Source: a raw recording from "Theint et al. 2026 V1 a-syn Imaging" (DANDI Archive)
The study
Lewy body dementias involve alpha-synuclein aggregates in cortical neurons and impaired visual perception. The authors inject primary visual cortex (V1) of Thy1-jRGECO1a mice with alpha-synuclein pre-formed fibrils, which seed aggregates, or a control solution, and image the awake mice through a cranial window over the following months.

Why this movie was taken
It is one of many recordings of spontaneous and visually evoked activity. Here the awake, head-fixed mouse faces a black screen 2 months after injection; the file does not say which injection it had. Two-photon imaging, upper layers of V1. jRGECO1a, a red calcium indicator, brightens in neurons and their processes when they fire; aggregates are not reported. Left: fluorescence. Right: rise above baseline (dF/F against each pixel's 30th percentile in this clip), black 0% to white +74%, smoothed; faint flickering grain is photon noise. A 59.6 s excerpt (raw frames 1366-1965 of 3000, 10 Hz), 4 averaged per frame, 0.4 s apart; 150 frames. Pixels 1.1 µm. Rigidly aligned; motion in depth remains and bleaching is uncorrected. The picture may be rotated or mirrored.

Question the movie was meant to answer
Which cells or processes are spontaneously active without a visual stimulus, when, how often, and together or separately?

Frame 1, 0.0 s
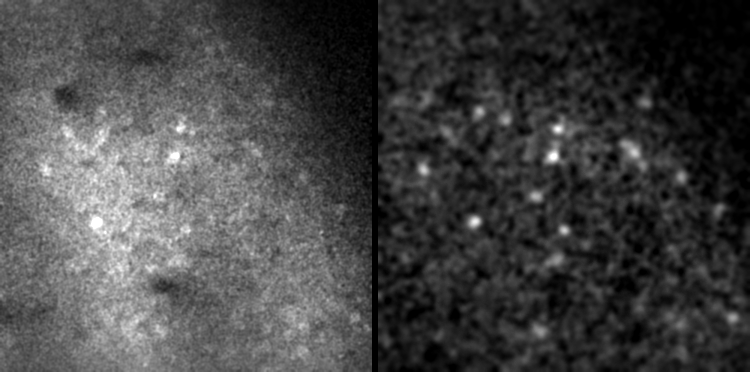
The tissue is upper-layer visual cortex in an awake mouse. Thy1 drives jRGECO1a mainly in excitatory pyramidal neurons, whose cell bodies sit in a dense felt of dendrites and axons, the neuropil. When a neuron spikes, voltage-gated channels admit calcium, which binds the indicator and brightens it; pumps and buffers then clear the calcium. In V1 of anaesthetised Thy1-jRGECO1a mice the signal halves in about 0.11-0.18 s after a response [PMC6181368], so a soma that stays bright for a second or more has probably kept spiking. With only a black screen in view, firing should come mostly from recurrent cortical input, thalamic drive and arousal or movement. The recording asks which neurons fire, how often and whether together; alpha-synuclein aggregates, if this animal has any, are not visible here.

At this moment a sparse, scattered set of neurons is already calcium-loaded: about ten compact spots, roughly 10-15 µm across and so probably somata, stand above their own baselines, while the neuropil between them is only mildly raised. The strongest include a pair about 35 µm apart in the centre of the field and a cell roughly 110 µm away, all also bright in raw fluorescence. Dark gaps are probably blood vessels. The shared elevation suggests co-activation, but one frame cannot show when each cell began firing, and a small shift in depth could also brighten several somata at once.

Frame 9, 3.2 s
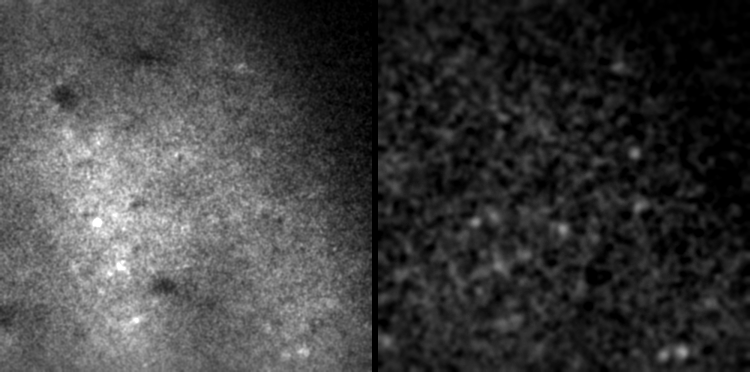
The network passes from one active group of neurons, through a field-wide lull, to a largely different group. The first set is already unloading calcium by 0.4 s, but unevenly: the strongest cells fade by about half while one neighbour about 24 µm away climbs to about 45% above its baseline. That mix favours separate firing over a depth shift raising all the somata together.

By 1.2-1.6 s almost everything, neuropil included, sits at or below baseline. Because neuropil sums the activity of many dendrites and axons, this may be a brief drop in shared synaptic drive, as seen in quiet wakefulness in other recordings. The vessels and the resting pattern of somata stay in place, so there is no sign that the plane jumped.

Neuropil then recovers, and a previously quiet neuron near the lower vessel lights up at 2.0 s. By 2.8 s it is stronger, joined by a close neighbour and a distant cell near the dim edge. Both main cells lose about half their signal by 3.2 s, consistent with short bursts, while a pair at the opposite margin stays raised.

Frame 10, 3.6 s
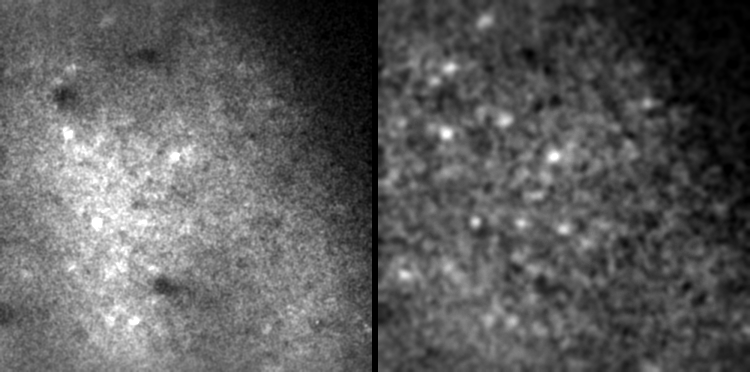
The local network swings into a broad, synchronous upswing: within one 0.4 s step the field's mean dF/F rises from about 8% to 21%, neuropil included, and roughly ten somata brighten together. The strongest are a neuron just beside the upper-left vessel, which goes from about 20% to 70%, and a central neuron about 120 µm away, which goes from about 10% to nearly 70%. The central soma is at the same site as one of the pair bright at 0.0 s, so this is its second burst. Such a distributed, near-simultaneous rise suggests shared input, perhaps a recurrent cortical burst or an arousal or movement signal; neither pupil nor running is shown, so the source is a guess.

Recruitment is selective. Two neurons already mildly raised at 3.2 s strengthen or hold, whereas the pair at the far margin falls back towards baseline. That turnover argues against a uniform brightness change, and a loss within 0.4 s is well within what this fast indicator allows once spiking stops. The resting pattern of somata and vessels does not change, so the upswing is probably mostly real activity.

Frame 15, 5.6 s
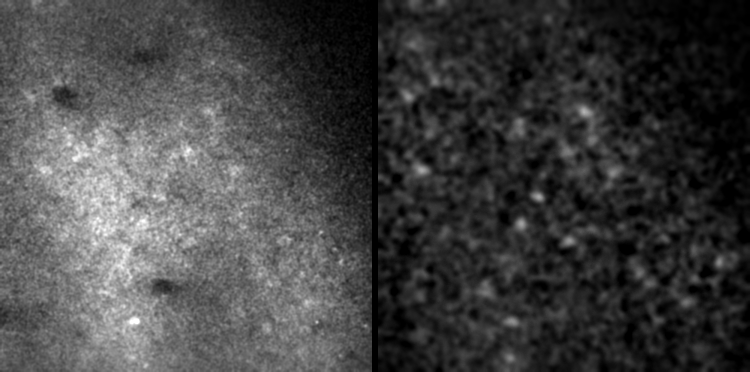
The synchronous upswing breaks up into smaller, staggered events while shared drive to the network wanes: the field's mean dF/F falls from 21% to about 10% by 5.6 s, with a small rebound at 5.2 s, and few neurons stay raised. The brightest central neuron stays near the top of the scale at 4.0 s, then slides from about 50% at 4.4 s to 30% at 5.2 s and is near baseline at 5.6 s. That is slower than calcium clearance alone, so its firing probably tapered off rather than stopped. The neuron beside the vessel halves by 4.0 s and is back to its starting level at 4.4 s, as expected of a shorter burst.

Other neurons take turns. A cell at the far side peaks at 4.0 s, the neighbour about 35 µm from the central cell, also active at 0.0 s, rises at 4.4 s and peaks at 4.8 s, and a different mid-field cell appears at 5.2 s and is already weaker at 5.6 s. This succession suggests sparse, largely individual firing once the common input is gone. The vessels and resting somata keep their pattern, so the brief appearances are more likely short bursts than cells drifting through focus.

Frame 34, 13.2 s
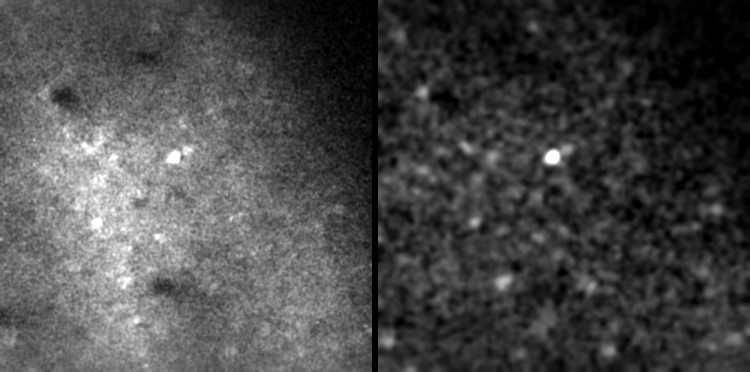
The network sinks into a second lull, recovers in steps, and then swings into a broad upswing that leaves one neuron firing far harder than its neighbours. At 6.8 s a pair of cells near the far margin is still raised, but by 8.0 s neurons and neuropil almost everywhere sit at or below baseline, as deep as the first lull. A loss of shared synaptic drive is plausible, since the vessels and resting somata keep their pattern.

Recovery changes its cast: neuropil is only faintly back at 9.6 s; at 10.8 s two mid-field cells and one distant neuron fire, the distant one at almost 70% for two frames; and by 11.6 s the field has sagged again. Between 12.4 and 12.8 s neuropil then rises across most of the field in one step, from about 5% to 15%, and several somata brighten with it, suggesting a new common input.

The central soma that led at 3.6-4.0 s climbs with this upswing, to about 40% at 12.8 s, and by 13.2 s it reaches the top of the dF/F scale and stands out in raw fluorescence while the neuropil is already falling. Its immediate neighbour rises much less, so the central cell probably converts the shared drive into a strong burst of its own.

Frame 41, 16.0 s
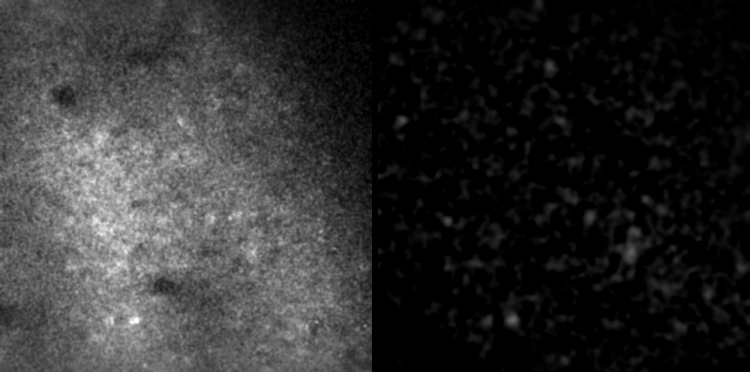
The strongly firing central neuron winds down its burst while the network passes through another brief shared upswing and then a third lull. Its soma is still at the top of the dF/F scale at 13.6 s, then falls to about 55% at 14.0-14.4 s, 45% at 14.8 s and 30% at 15.2 s. This slow slide outlasts clearance of calcium by the fast indicator, so the cell probably kept spiking at a falling rate.

At 14.4 s the neuropil rises broadly and several other neurons brighten, notably one beside the upper-left vessel and one above the lower vessel. At 14.8 s the upswing crests and its leaders change: a far-margin neuron reaches the top of the scale, and a flank neuron and one below the lower vessel reach about 70%. A common input probably recruits different cells in quick succession. By 15.2 s the field has collapsed, with the cell below the vessel and a small far-margin group still raised.

The dimming is uneven at 15.6 s and nearly complete by 16.0 s. A soma above the lower vessel, conspicuous in raw fluorescence at 14.0 s, has lost its extra brightness gradually by then but remains faintly visible, which looks like falling activity. Withdrawn shared drive therefore explains this lull well.

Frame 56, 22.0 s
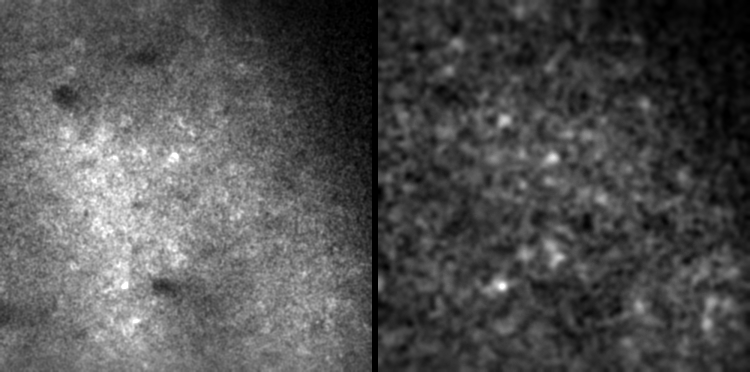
The network stays in its third lull for several seconds, with only isolated neurons firing, and then swings abruptly into another broad upswing. Neuropil is lowest at 16.4 s and only weakly recovered afterwards. Even so, the far-margin neuron that led at 14.8 s returns to the top of the dF/F scale at 17.2 s, with a weaker cell about 45 µm away. It is nearly quiet at 17.6 s, climbs again from 18.0 to 18.8 s to about 60%, and rises once more at 20.0 s, so it fires at least three separate times while the field is quiet. The flank neuron that was active at 14.8 s fires at 18.0-18.4 s and is gone by 19.2 s, and a mid-field neuron brightens at 20.0 s. These cells probably crossed threshold on their own local input, with little shared drive.

Neuropil is still low at 21.6 s and then, in one 0.4 s step to 22.0 s, rises across most of the field to about 16%. Several quiet somata brighten with it, including one beside the lower vessel, one in the upper-middle field and the central neuron of the 13.2 s burst. The vessels keep their outlines, favouring renewed common input, perhaps recurrent or arousal-related, over a depth shift. The cells prominent at 17-20 s are not the leaders now.

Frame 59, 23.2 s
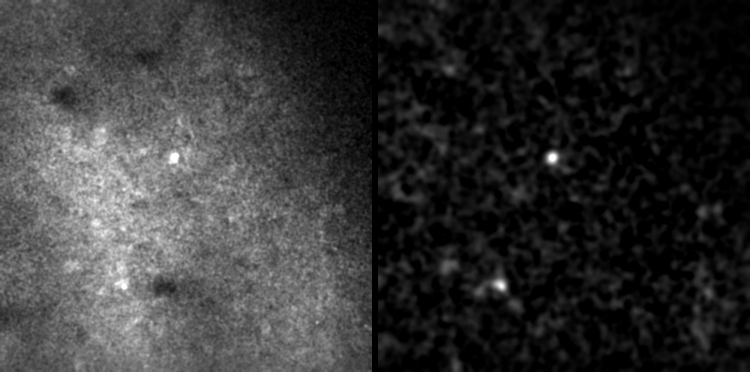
The shared upswing peaks and then collapses within about 0.8 s, leaving one central neuron firing over a quiet network. At 22.4 s more than ten somata are raised together, led by the neuron beside the lower vessel and one in the upper-middle field, with a close pair toward the dim edge and a mid-field cluster. This looks like the crest of a common synaptic input that only some cells convert into strong firing.

By 22.8 s neuropil has dropped and most of these cells have faded, the edge pair almost completely. The central neuron, at the same site as the 13.2 s burst, instead strengthens, and by 23.2 s it still stands out, also in raw fluorescence. The lower-vessel cell also holds about 60% of extra signal through 23.2 s while the field falls below 4%. Both neurons probably kept spiking after the shared drive ended.

Losses within 0.4 s in the other cells fit an indicator that halves in under 0.2 s once spiking stops. The vessels and resting somata hold their pattern, and a uniform dimming would not spare two cells, so this is probably a real split between brief followers and sustained firers.

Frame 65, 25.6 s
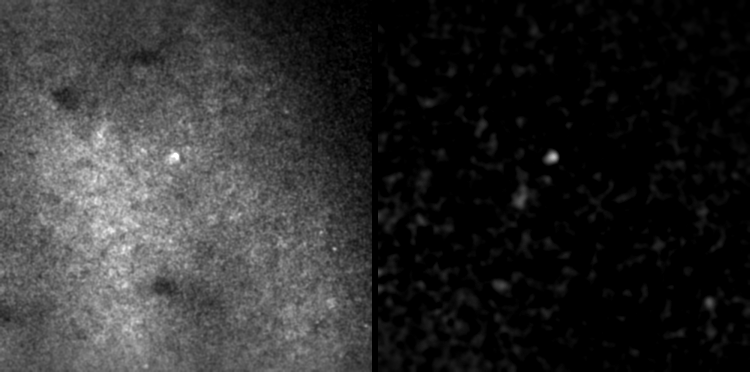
The network falls into another lull, in which one central neuron keeps returning while its neighbours fire briefly or stay silent. The lower-vessel cell has mostly faded by 23.6 s, whereas the central neuron stays bright and a distant soma lights up at about 45% on its own, halving by 24.0 s. By then the central neuron has also nearly disappeared, falling from about 60% to 15% in one step, and several faint somata appear on the far side of the field.

Neuropil sinks through 24.4-24.8 s, reaching baseline, yet the central soma reappears at the same spot at 24.8 s at over 40%, strengthens slightly at 25.2 s and is weaker at 25.6 s. Its sudden loss is compatible with this indicator's fast decay once spiking stops, and the vessels and resting somata keep their pattern through both steps. I therefore lean towards two separate bursts, the second fired with almost no shared drive, although a very small focus change at one cell cannot be excluded. The faint patch just beside it at 25.2-25.6 s may be weak activity in another cell or process, while neuropil recovers only slightly.

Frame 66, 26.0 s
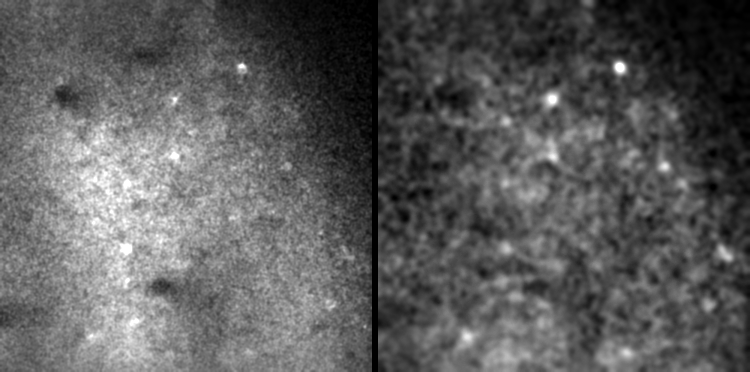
The network leaves its lull in a single 0.4 s step: the field's mean dF/F jumps from about 1% to 21%, neuropil rises nearly everywhere, and two neurons that were inconspicuous at 25.6 s fire strongly, one near the dim edge and one in the upper-middle field, both above 70%. The dim-edge cell sits at the site that fired at 2.8 s. Several others, including some toward the far margin, rise more weakly. The central neuron adds little: its signal goes up only with the general rise and it stands out less from its surroundings, as expected if its own burst is ending.

A soma above the lower vessel, invisible at 25.6 s, also brightens to about 50% and is prominent in raw fluorescence because it lies in the bright flank. Vessels and resting somata hold their pattern across the step, so the upswing is probably a real common input rather than the tissue returning to its usual depth. The two leading cells far exceed the general rise, which points to true firing.

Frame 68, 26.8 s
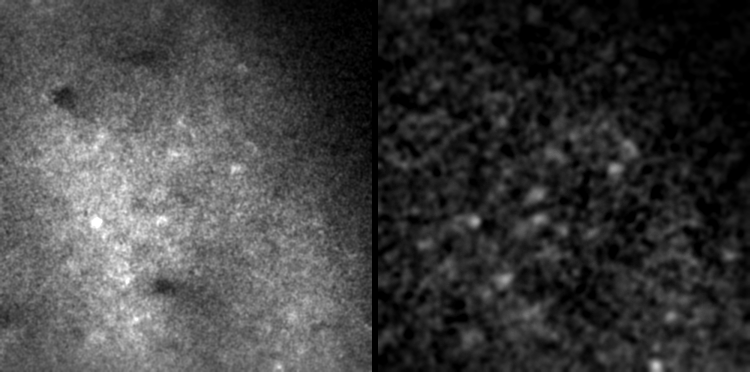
The network's upswing collapses within 0.8 s, from about 21% to 8% across the field, and activity passes through a quick succession of different cells. Of the two leading neurons, the one near the dim edge weakens in steps and is nearly gone by 26.8 s, so it probably fired on for a few tenths of a second. The upper-middle one drops from over 70% to 25% by 26.4 s and is at baseline by 26.8 s, a decay this fast indicator allows after a brief burst.

At 26.4 s four other somata brighten toward the dim side of the upper-middle field. Two have gone by 26.8 s, while a close pair persists, one of them now weaker and ring-like, as expected of an indicator excluded from the nucleus. A few mid-field cells then appear as neuropil falls.

The soma above the lower vessel that had brightened at 26.0 s fades, and another about 45 µm away, at the site of a cell active at 0.0 s, rises to about 40% and looks very bright in raw fluorescence because of its high baseline. The vessels and most resting somata are unchanged, so these are better read as short, separate events than as a new plane, though a small focus change cannot be excluded for the weakest.

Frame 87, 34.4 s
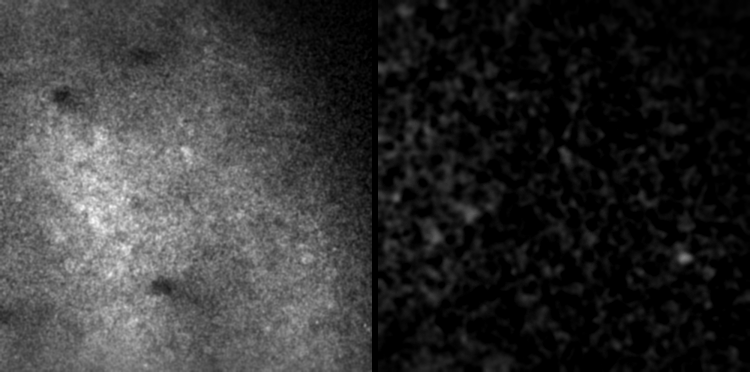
The network hands activity from one small group of neurons to another, with a lull between bouts. At 27.2 s the central neuron fires again, to the top of the dF/F scale, with a close neighbour at about 45%, while the field is low; it is still near the top at 27.6 s. At 28.0 s the neuropil is raised across most of the field, the central cell is fading, and a neuron about 40 µm from it and another near the dim edge flash strongly. By 28.8 s all have faded, yet at 29.2 s two neurons about 70 µm apart near the far margin burst hard, with a weaker cell by the lower vessel; one of the two rises again at 30.0 s. Strong firing therefore does not require a field-wide rise at the same moment.

At 30.8 s three mid-field neurons within about 40 µm of one another fire together, each near 60-65%, and are almost quiet 0.4-0.8 s later. Such tight timing suggests shared local input.

From 31.6 to 33.2 s almost all neuropil and somata lie near or below baseline, a lull not quite as deep as that at 24.8 s. Shared synaptic drive has probably fallen. By 34.4 s neuropil recovers only along the bright flank, while one ring-like far-margin soma, apparently not one of the earlier pair, is modestly raised.

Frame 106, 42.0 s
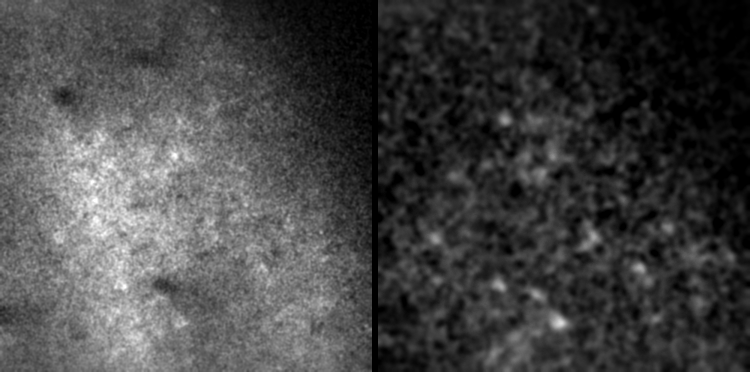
The network alternates between shared drive and silence, with small groups of neurons firing in turn. Neuropil recovers moderately by 35.6 s, to about 8%, yet few somata stand out, so this rise probably reflects input that few local cells convert into strong firing. At 36.8 s three neurons fire hard: two about 40 µm apart above the lower vessel, which are the same sites that fired together at 30.8 s, and a third over 100 µm away in the bright flank. The repeat makes a shared local input to the pair more likely than chance. One of the pair is quiet again within 0.4 s, the other more slowly.

By 38.4-38.8 s neurons and neuropil almost everywhere are at or below baseline, a lull deeper than that at 32-33 s. A soma still clear in raw fluorescence shows almost no rise, so indicator brightness alone does not mean firing. Withdrawn shared drive is plausible, as the vessels and resting somata keep their pattern.

Neuropil returns faintly at 39.6 s and broadly by 40.8 s, when two neurons about 115 µm apart lead. At 41.6 s these have given way to two others about 180 µm apart, one beside the lower vessel and one upper-middle, both near 60%. By 42.0 s those are weaker and about eight others are moderately raised, strongest below the lower vessel. Its neighbouring elongated signal may be a process or local neuropil.

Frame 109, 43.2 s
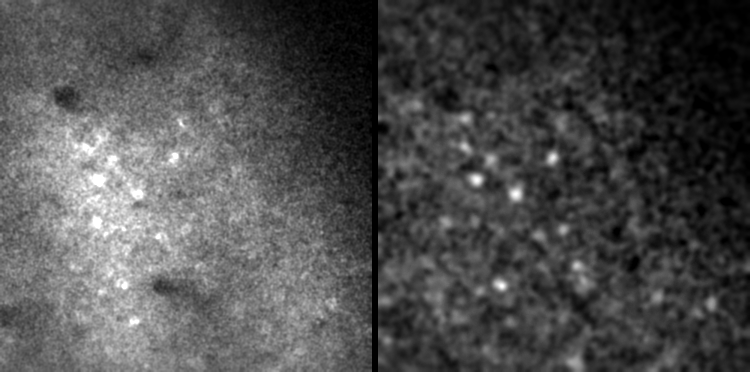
The network passes from one neuron's burst into a new, wider group of active cells. The central neuron of earlier bursts, already about 30% up at 42.0 s, jumps above 70% at 42.4 s as the neuropil rises, stays there at 42.8 s while the field falls from about 13% to 6%, and has partly decayed by 43.2 s. Shared drive may have triggered this burst, but the cell outlasts it by continuing to spike. A neuron at the lower margin also flashes to the top of the scale at 42.4 s and halves by 42.8 s. The neuron beside the lower vessel, active at 41.6 s, strengthens again at 42.8 s and stays raised, whereas the cell below that vessel, still active at 42.4 s, has faded.

By 43.2 s neuropil has risen broadly once more, to about 14%, and two flank neurons about 45 µm apart become strongly active together, from below 20% to over 65% in one step, with several weaker cells, suggesting shared input. Many flank somata sharpen at once in raw fluorescence as they brighten, but the vessels and quiet somata do not change, so this is probably mostly real recruitment.

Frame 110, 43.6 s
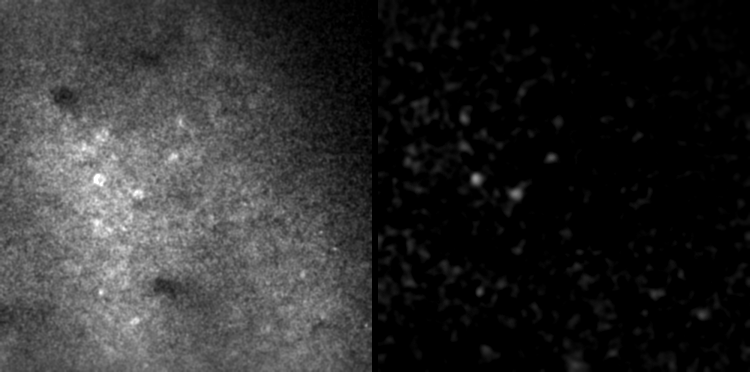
The network's shared upswing collapses within one 0.4 s step: neuropil falls from about 14% to baseline or below almost everywhere, keeping only a patchy remnant along the bright flank. The two flank neurons that led the upswing stay raised at about half their signal, and the central cell is fainter still. Their partial loss fits calcium being cleared after a joint burst.

The active neuron beside the lower vessel falls from about 60% to under 10%, while a previously weaker cell about 23 µm away remains faintly raised. A loss of that size in one step is what this indicator allows if spiking stopped early in the interval. In raw fluorescence one of the flank leaders shows as a ring around a dim nucleus, as expected because the indicator carries a nuclear export signal [PMC4846379]. The vessel shadows and the resting somata are not measurably altered, so the simplest reading is that shared synaptic drive was withdrawn abruptly and most cells stopped firing together.

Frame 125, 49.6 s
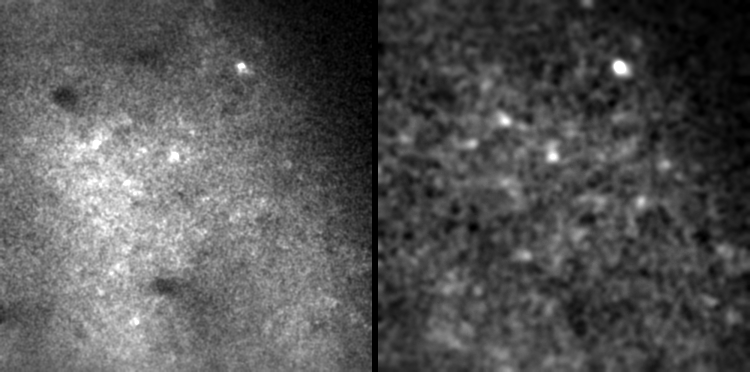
The network falls into its longest deep lull yet, then climbs back in stages. From 44.0 to 44.8 s almost every neuron and process lies at or below baseline, and at 45.6 s little has returned. By 46.4 s neuropil is partly up only around and below the lower vessel, and at 46.8 s the far-margin neuron that fired repeatedly at 17-20 s reaches about 55%, with a flank soma also raised. This local bout has mostly faded by 47.6 s.

At 48.8 s neuropil is weakly up across most of the field, yet no soma stands out, as expected if shared synaptic input builds before local cells reach threshold. At 49.2 s the central neuron rises to over 40% although the field has not changed, so at least one cell leads the main upswing. By 49.6 s neuropil has nearly tripled, the central cell is near 70%, and a neuron near the dim edge, at the site that burst at 26.0 s, reaches the top of the dF/F scale, bright in raw fluorescence too. A third, upper-middle neuron also exceeds 60%. The vessels and resting somata keep their pattern, so shared input rather than focus probably drives both the silence and the recovery.

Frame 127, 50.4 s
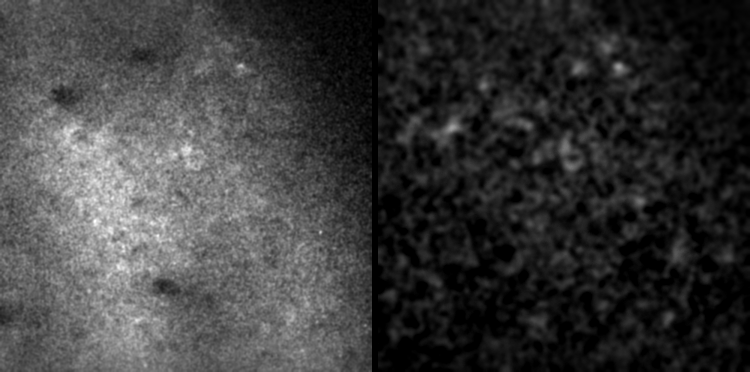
The network's shared upswing collapses over 0.8 s, while the neuron near the dim edge finishes its burst. The field falls from about 18% to 12% by 50.0 s and 6% by 50.4 s, yet that soma stays at the top of the dF/F scale at 50.0 s and is only half as bright at 50.4 s. It outlasted the common input, so it probably fired on briefly. Of the two weaker leaders, the upper-middle cell roughly halves by 50.0 s and the central one falls from about 67% to 19%, both within what this fast indicator permits once spiking stops.

By 50.4 s several faint somata remain or appear: a ring-like cell about 25 µm from one former leader, another in the bright flank below the upper-left vessel, and two beside the fading burst neuron. Several of these were already raised at 50.0 s and simply stand out as the neuropil drops. Rings around dim nuclei are normal for this cytoplasmic indicator, although the background pattern is slightly less stable in this frame, so a small focus change is possible. Shared drive has probably waned, leaving weak local firing.

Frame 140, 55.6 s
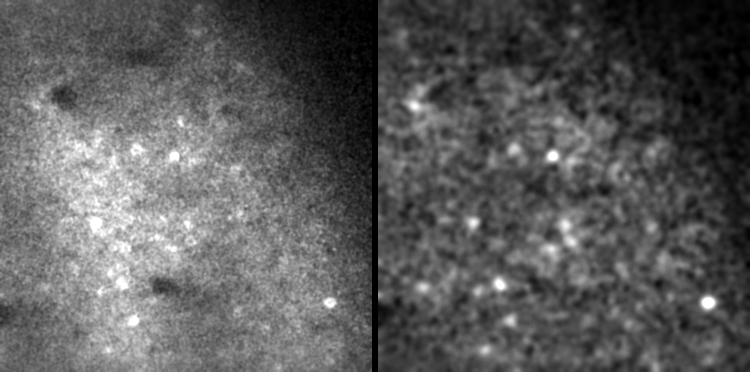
The network sinks into another lull, in which only a few neurons fire, then recovers in a stepwise upswing. At 51.6-52.4 s the field is near baseline, yet the dim-edge neuron, at the site of the 49.6 s burst, returns to 60-70% for three frames, and a flank neuron over 200 µm away rises with it to nearly 40%. They probably fire on local input, without field-wide drive. Both have faded by 52.8 s, when a mid-field cell is active, and no soma stands out strongly at 54.0 s.

At 54.8 s neuropil rises in one step from about 3% to 10% with no strong soma. At 55.2 s, as it reaches 13%, the central neuron jumps to the top of the scale and the lower-vessel and flank neurons exceed 60%. By 55.6 s the field is at 20% and more than ten somata are up, led now by the far-margin neuron, with the central one still strong. Neuropil thus precedes strong firing by one frame here, which fits shared input building before cells reach threshold, though sampling at 0.4 s makes this a weak test. Many somata sharpen together as they brighten, while the vessels and resting cells hold their pattern, so most of this recruitment is probably real.

